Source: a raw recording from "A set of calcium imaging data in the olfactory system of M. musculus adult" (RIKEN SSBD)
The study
The authors use in vivo two-photon GCaMP imaging in adult mice to record olfactory sensory neurons, their axon terminals in glomeruli, and mitral/tufted cells, comparing activity during nasal airflow and during odors at several dilutions.

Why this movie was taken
It is one trial of a concentration series with amyl acetate, ethyl hexanoate and blanks; this one is amyl acetate 1:2700 (inferred from the file label). The mouse is tracheotomized, with artificial sniffing, one cycle per 0.6 s (inferred). GCaMP3 reports calcium in mitral/tufted cells, probably their dendrites in glomeruli (inferred). Both panels show the same 509 x 24 µm strip, 0.66 µm per pixel. Top: fluorescence, gray, lightly smoothed. Bottom: dF/F against the mean of 48-53 s, 4 µm blur: black no change, red +30%, yellow +80%, white +150% or more, blue -25%, cyan -50%. The 207 frames, 0.106 s apart, each average 3 scans and cover 48.0-69.8 s of a 73 s recording. Odor times are not recorded; onset near 55 s is inferred from sampled trials of the series. No motion or bleaching correction; detector offset not subtracted.

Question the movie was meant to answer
Does mitral/tufted fluorescence change during the trial at this odor dilution, and if so where, when and in which direction?

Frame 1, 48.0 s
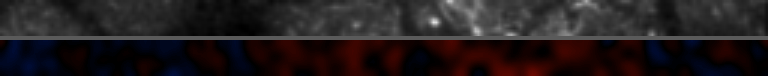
Mitral and tufted cells are the output neurons of the olfactory bulb. Each sends its main dendrite into one glomerulus, where a tuft receives glutamate from the axons of sensory neurons sharing one odorant receptor. Depolarisation and spikes bring calcium into the tuft, which GCaMP3 reports. Periglomerular, short-axon and granule cells can inhibit the output neurons, so an odor may raise calcium in some glomeruli and lower it in others. Airflow alone can also drive sensory neurons, some of which are mechanosensitive, so artificial sniffing probably sets a rhythmic background. The trial asks whether dilute amyl acetate shifts activity away from that background.

The strip probably crosses several glomeruli: broad, diffusely fluorescent patches look like neuropil, the brighter threads and spots in one stretch could be dendrites or small cell bodies, and the dark gaps may be vessels or spaces between glomeruli.

The cells are now in the presumed pre-odor state. Calcium is slightly above the reference mean across the central and bright-threaded patches, and near or slightly below it toward both ends. This frame belongs to its own reference window, so the broad, weak rise could be a sniff-linked phase, spontaneous activity, slight tissue movement or noise; one frame cannot separate them.

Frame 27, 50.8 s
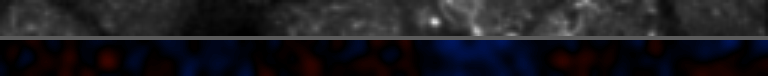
The output neurons stay in their pre-odor state, and their calcium already pulses with the artificial sniff. The far part of the threaded stretch rises to about 5-8% above the reference mean near 48.5, 49.1, 49.7 and 50.3 s and falls to about 6-8% below it in between, a repeat of 0.6 s. The central and near threaded patches follow more weakly, so the weak central rise at 48.0 s was one phase of this cycle, and the slight low now around the brightest threads is another. No glomerular patch settles at a new level.

The outermost opposite-end patch runs in opposite phase, high when the far stretch is low, whereas the inner patch beside it rises with the rest. That reversal falls at the dark border between two neighbors, as expected if glomeruli differ in sniff phase; tilt should change gradually along the strip. Airflow-driven sensory input is the likely source: in other work, sensory and output neurons lock to sniffing without odor (PMC7378796). Slight movement may still contribute. An odor response will have to outlast or exceed these swings.

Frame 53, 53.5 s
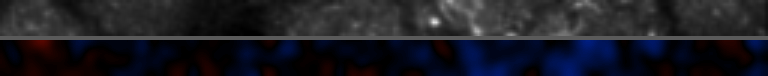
The output neurons are still pulsing around their pre-odor calcium level, with no glomerular patch holding a new state. In the far part of the threaded stretch, signal peaks 3-7% above the mean near 50.9, 51.5, 52.1, 52.7 and 53.3 s and dips 5-8% below it near 51.3, 51.8, 52.4, 53.0 and 53.6 s. The current low is thus one trough of the 0.6 s sniff cycle, not inhibition. The near threaded patch follows slightly later and drifts about 2% down.

The outermost opposite-end patch keeps its opposite phase, high near 51.7 s and low near 52.1 and 52.7 s, which rules out a uniform brightness change. The inner opposite-end patch instead moves with the far stretch, although it lies next to the outermost one. Two steady phase groups with a sharp boundary fit glomeruli driven by airflow at different points of the sniff better than tilting tissue, though a small movement component cannot be excluded.

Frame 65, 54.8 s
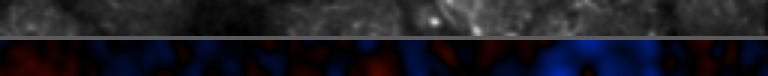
The output neurons are still pulsing around their pre-odor calcium level in step with the artificial sniff. The far part of the threaded stretch is low at 53.5, 54.1-54.2 and 54.8 s and slightly above the mean at 53.9 and 54.5 s, two more cycles of the 0.6 s repeat.

The near threaded patch is lowest slightly later, at 53.7 and 54.3 s, while the outermost opposite-end patch is high when the far stretch is low. Airflow-driven input arriving at different phases could explain this; in other work, mitral and tufted cells differ in sniff phase without odor (PMC7378796). The fall in the far stretch, about 8% within 0.2 s, is not too quick for the reporter, since GCaMP3 decay times near 0.2 s have been measured in beating heart cells (PMC4630588). The inner opposite-end patch stays in step with the far stretch rather than with its outer neighbor, which argues against tilt as the main cause. No patch shows a lasting response, and the current low is another trough rather than evidence of inhibition.

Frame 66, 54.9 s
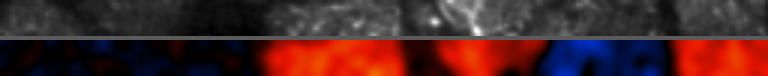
Output neurons in three glomerular patches have abruptly switched on, most likely the first response to amyl acetate. Within about 0.1 s, calcium in the central patch, the near threaded patch and the patch beyond the far threaded stretch rises from near baseline to roughly 33%, 23% and 30% above it on average, well beyond every earlier swing. The timing fits the inferred onset near 55 s. Spots and threads brighten in place and the gaps between patches stay near baseline, so tissue movement is a poor explanation.

The near-simultaneous start probably means that one inhalation carried odor to several receptor types, whose axons then released glutamate onto the mitral/tufted tufts in their glomeruli. An airflow change at valve opening is an unlikely cause alone, because a blank trial of the same strip shows no such step at this time.

The patches at the opposite end stay near baseline, showing that the response is selective. The far threaded stretch remains below the mean, as it already was at 54.8 s, so odor-evoked inhibition there is not yet established.

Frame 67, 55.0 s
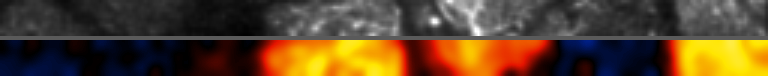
The mitral/tufted tufts in the three responding glomerular patches are still taking up calcium. Within another 0.1 s, signal in the central patch and the patch beyond the far threaded stretch climbs to roughly 60-80% above the mean, while the near threaded patch lags at about 40-60%. Continued spiking during the same inhalation probably drives this climb, although GCaMP3 also reports calcium with a delay, so part of it may reflect earlier spikes. The unequal heights could come from different receptor sensitivity to amyl acetate or different local inhibition; baseline brightness also affects dF/F.

The responses grow in place with sharp borders, as expected if each tuft is confined to its own glomerulus. The far threaded stretch moves back toward the mean, which weakens the case for odor-evoked inhibition and fits the recovery from another sniff-linked trough, though stray light from its active neighbors could add to it. The opposite-end patches remain near or slightly below baseline, so the selectivity holds.

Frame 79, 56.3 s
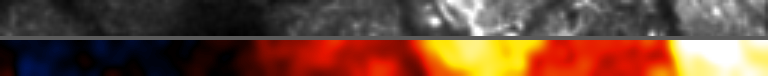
The responding glomeruli now split by time course: mitral/tufted tufts in the central patch fire only a transient, while two others stay active. Central calcium peaks near 55.4 s at about 110% above the mean, then falls to about 23% by 56.3 s, with its threads fading in place. A time constant near 0.5 s suggests that spiking largely stopped. Local inhibition, reduced glutamate release or sensory adaptation could each do this. A general loss of odor is unlikely, because the near threaded patch pulses between about 70 and 90%, and the patch beyond the far threaded stretch reaches about 140% by 55.6 s and stays above 110%.

The far threaded stretch was not inhibited after all: it climbs late to around 30%, dipping near 55.4 and 56.0 s with the 0.6 s sniff rhythm. A blank trial shows a smaller climb here, averaging about 5-10%, so airflow or drift may supply part of it.

The outermost opposite-end patch keeps pulsing around baseline. The inner one sits about 2-3% low with its pulses flattened, a hint of weak suppression.

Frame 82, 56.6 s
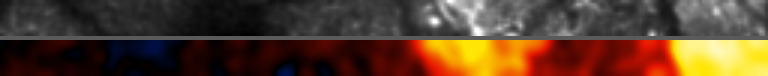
The mitral/tufted tufts in the central glomerular patch have nearly finished their transient: calcium falls smoothly from about 23% to 5% above the mean within 0.3 s, with small spots at baseline. No sniff ripple rides on this fall, so little spiking probably remains. Its time constant, roughly 0.2-0.35 s, is within the range reported for GCaMP3 in other cells (PMC4630588), so movement is not needed to explain it. No sustained inhibition below baseline is visible.

The persistent responders sag together, the near threaded patch from nearly 90% to just above 60% and the patch beyond the far threaded stretch from about 137% to 100%, and both have just begun to turn up again. A pause between inhalations therefore explains most of this sag, with adaptation possible beneath it.

The far threaded stretch halves to about 17% at 56.6 s, 0.6 s after its 56.0 s dip, which supports a sniff-locked component. Only the outermost opposite-end patch rises as it falls; its inner neighbor stays level, which argues against tilt.

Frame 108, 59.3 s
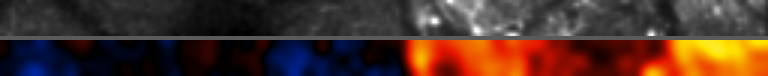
The persistent responders are now winding down while every sniff still drives them. Averaged over a cycle, the near threaded patch declines from about 65% to 40% above the mean and the patch beyond the far threaded stretch from about 105% to 60%, each swinging some 10% either way. A decline over several sniffs favors adaptation, growing inhibition or falling odor. The near patch now peaks about 0.15 s before the far stretch, whereas before the odor it peaked slightly after it, so odor has shifted its sniff phase.

The margin beside the central gap instead climbs to about 50%, where a small structure brightens. The same late climb occurs at two stronger dilutions but not in a blank, so a late-recruited cell or tuft fits better than focus drift.

The central patch drops below baseline by 57.0 s, averages 5% low, and loses nearly all its sniff ripple, which a blank keeps. This suppression is probably neural, not drift or movement. In other work, such suppression usually accompanies reduced glutamate input (PMC8059884). The far threaded stretch swings on, its mean falling from about 18% to 8%.

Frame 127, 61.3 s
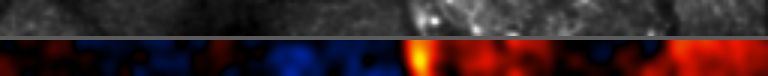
The mitral/tufted tufts in the persistent glomeruli are losing calcium, and odor drive has probably just ended. The patch beyond the far threaded stretch still pulses with each sniff, peaking near 68%, 64% and 56% above the mean at 59.7, 60.3 and 60.9 s, then slides to about 23% by 61.3 s with no new pulse so far. The same patch falls near this time at two stronger amyl acetate dilutions, and the near threaded patch does so with another odor, so offset near 61 s is likelier than adaptation alone. Here the near patch also weakens, its peaks sliding from about 44% to 38% and its troughs to 16%, but it keeps its rhythm.

The margin beside the central gap does the opposite, reaching about 57%, with its center near 75%. Its separation from the fading tufts fits a separate, slowly decaying cell or process.

The far threaded stretch sinks toward baseline while still swinging, so its weak response is ending. The central patch stays 5-6% low and nearly free of sniff ripple while its neighbors pulse, which strengthens active suppression over bleaching or drift.

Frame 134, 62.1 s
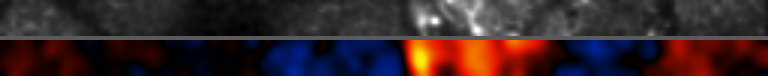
The two persistent glomeruli are now parting ways, and an inner patch at the opposite end is being released. Mitral/tufted tufts beyond the far threaded stretch are close to recovery: their calcium slides from about 23% to 9% above the mean with little rebound, so little spiking probably remains. The near threaded patch instead climbs from about 16% to 38% by 61.5 s, falls to 16% at 61.9 s, and is back near 32% by 62.1 s, so inhalations still drive its cells, perhaps through residual odor.

The inner opposite-end patch, slightly low and weakly pulsing until now, rises to about 8% at 61.6 s. The same release follows the odor at two stronger dilutions, which fits suppression ending when the odor stops. The outermost patch also reaches about 9% at 62.0 s, within its blank range.

The far threaded stretch swings around baseline, high at 61.8 s and low near 61.4 and 62.1 s, about a quarter cycle after the near patch. The margin beside the central gap holds near 60%, largely ignoring the rhythm, and the central patch stays about 7% low.

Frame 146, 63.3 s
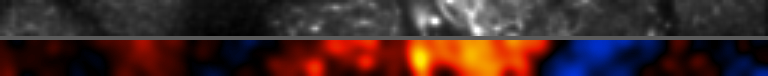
Mitral/tufted tufts in the central glomerular patch have fired again, about 8 s after their first transient began. Their calcium stays about 7% low through 62.5 s, edges up to 5% low by 62.9 s, then jumps to about 9% above baseline at 63.1 s and 16% at 63.3 s, with spots and threads near 30-40%. They brighten in place while the near threaded patch is in a trough at 63.1 s, so shared movement explains this poorly. A fresh pulse of odor is unlikely, because the patch beyond the far threaded stretch, a strong responder, is back at baseline. Release from suppression about 2 s after the probable odor offset fits better; a spontaneous burst remains possible.

The near threaded patch dips at 62.5 and 63.1 s, then reaches about 46%, so sniff-linked drive persists there. The inner opposite-end patch also pulses more strongly, to about 10%. The far stretch sinks to 10-12% low, and its sniff swings are shrinking, possibly the start of suppression, though drift is not excluded. The margin beside the central gap still holds near 58%.

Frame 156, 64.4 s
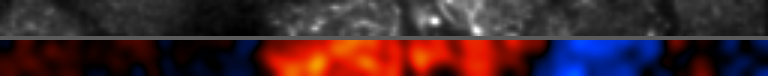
Mitral/tufted tufts in the central glomerular patch are being re-excited in repeated pulses. Their mean calcium falls to about 10% above baseline by 63.6 s, jumps to 32% at 63.9 s, sags to 22%, then reaches about 35% at 64.4 s, with the brightest parts near 50% and activity spreading from spots into most of the patch. Peaks near 63.3, 63.9 and 64.4 s match the sniff cycle, so an isolated spontaneous burst now looks less likely. Inhalation-linked input, probably amplified by release from suppression, fits better.

The near threaded patch peaks near 63.4 and 64.1 s and sinks to about 20-25% at 63.8 and 64.4 s, out of step with the central patch by a fraction of a cycle. Glomeruli with different sniff phases would do this. The margin beside the central gap finally decays, from about 58% to 32%.

The far threaded stretch stays 7-16% low through two cycles, deepest now, and its sniff swings have shrunk to a third of their earlier size. A drifting focus would be unlikely to do both, and a blank keeps its swings, so suppression is now plausible.

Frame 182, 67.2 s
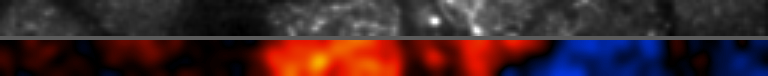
Mitral/tufted tufts in the central glomerular patch have moved from separate pulses to sustained activity with a smaller sniff pulse on top. Their mean calcium swings between about 30 and 50% above baseline, peaking near 65.1, 65.7 and 66.3 s, with one spot near 80%, and is now about 38%. This outlasts their first transient, so a brief rebound from suppression seems less likely. Lasting disinhibition or lingering odor, with calcium summing across sniffs, fits better, though odor timing is not recorded.

The near threaded patch keeps its 0.6 s pulses while weakening: peaks fall from about 36% near 64.7 s to 24% near 67.0 s, and troughs from 17% to 8%. Its drive is probably fading slowly rather than stopping. The margin beside the central gap keeps decaying, to about 10%.

The far threaded stretch stays about 10-18% low throughout, more than 4 s in all, with its sniff swings still only about 2%. A blank drifts 3-5% low there but keeps full swings. Lasting suppression therefore accounts for most of the low, while the opposite-end patches sit at or slightly above baseline.

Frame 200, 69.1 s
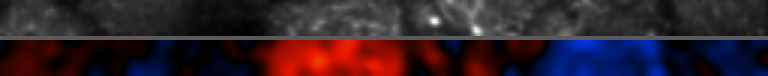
Mitral/tufted tufts in the central glomerular patch are starting to wind down from their second, sustained response. Their mean calcium peaks near 67.5 s at about 45% above baseline, with one spot near 75%, then steps down through sniff pulses of about 36% at 68.1 s and 35% at 68.7 s to about 24% by 69.1 s. This slow decline suggests that spiking is thinning rather than stopping, unlike the sharp end of the first transient. Weakening input or returning inhibition could both do this.

The near threaded patch still pulses every 0.6 s, but on a nearly recovered baseline: peaks near 18-19% at 67.7 and 68.2 s and 14% at 68.8 s, troughs of 1-4% in between. Its residual drive is still tied to inhalation. The margin beside the central gap, now at 5-10%, ripples weakly with it, partly perhaps as stray light from this neighbor.

The far threaded stretch stays about 9-17% low, now for over 6 s, consistent with lasting suppression. The patch beyond is 3-6% low where a blank stays near zero, so slow drift or weak suppression there remains possible.

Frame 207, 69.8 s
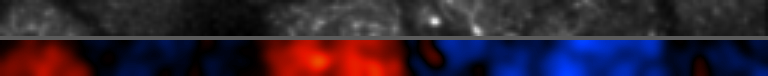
The output neurons close the movie with the sniff-locked component dominating except in the central patch. In the near threaded patch, calcium rises to about 10% above the mean at 69.4 s, then falls to about 9% below it by 69.8 s, with the brightest process dimming in place. The outermost opposite-end patch does the reverse, near baseline at 69.5 s and averaging 14% high at 69.8 s. It already ran opposite to the near patch before the odor, and its inner neighbor stays about 3% low, so glomeruli with different sniff phases explain this better than tilt. The near patch's low is deeper than earlier troughs, but one trough does not show inhibition.

Central mitral/tufted tufts ripple between 20 and 30%, so their second response has not ended. The far threaded stretch swings between 8 and 16% low and never leaves its low state.

Overall, the trial shows selective excitation, transient suppression of the central glomerulus and probable lasting suppression of the far stretch. The late central response probably follows odor offset, but odor times are not recorded.

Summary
Mitral/tufted cells, the output neurons of the olfactory bulb, receive glutamate from sensory axons in glomeruli, while local interneurons inhibit them. GCaMP3 reports the resulting calcium, probably in their dendritic tufts. Until 54.8 s, calcium pulsed around baseline every 0.6 s, matching the inferred sniff cycle. The outermost opposite-end patch pulsed in opposite phase to its neighbor, so airflow-driven input explains the rhythm better than movement.

At 54.9 s, three glomerular patches switched on within about 0.1 s. The central patch peaked near 110% at 55.4 s, was below baseline by 57.0 s, and stayed 5-7% low with almost no sniff ripple. The near threaded patch (70-90%) and the patch beyond the far threaded stretch (about 140%) declined over seconds, still pulsing; the latter lost its pulses after 61 s and recovered by about 62.5 s, probably after odor offset. The inner opposite-end patch was 1-3% low during the odor, then pulsed to about 10%. The far threaded stretch rose to about 30%, then sat about 10-18% low from 63 s, with its ripple reduced to a third. From 63.1 s the central patch fired again, reaching 30-50%, and was still above 20% at 69.8 s.

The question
Yes: fluorescence changes, mainly upward and in selected glomeruli. Three patches rise abruptly at 54.9 s, a step absent from a blank trial of the same strip; by 59.3 s two remain active and the central one is slightly low; at 63.3 s it is active again. Decreases also occur: the central patch from 57 to 63 s and the far threaded stretch from 63 s, both with reduced sniff ripple, which drift or bleaching would not produce. The far low at 54.9 s was only a trough. The blank drifts here too (far stretch briefly 10% high, later 3-5% low), so small changes of this size should not be assigned to odor. Onset near 55 s and offset near 61 s are inferred from signals in several trials, not logged, and each dilution was compared in one trial.

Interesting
1. The central glomerulus responds twice, about 8 s apart, suppressed in between. At 1:100 and 1:300 it shows the same first transient but stays suppressed to the end. Perhaps suppression outlasts strong odor, while weak odor clears and lets the cells rebound. The phases are clear; the mechanism is a guess. Repeats with logged valve times, varied odor duration and imaging of sensory terminals would test it.

2. The far threaded stretch shifts from weak excitation to suppression just before the central patch reactivates, whereas at stronger dilutions it stays excited. Less glutamate input or lateral inhibition could do this; in other work, suppressed calcium nearly always came with suppressed glutamate (PMC8059884). Confidence is moderate. Paired glutamate and calcium imaging, then local block of GABA receptors, would separate them.

3. Sniff phase is glomerulus-specific and changes with odor: the near threaded patch peaks slightly after the far stretch before odor but about 0.15 s before it during odor. The sharp phase border and the loss of ripple in suppressed glomeruli support a neural origin, though small movement may contribute. Changing the sniff rate, stopping nasal airflow and tracking a calcium-insensitive red marker would help.

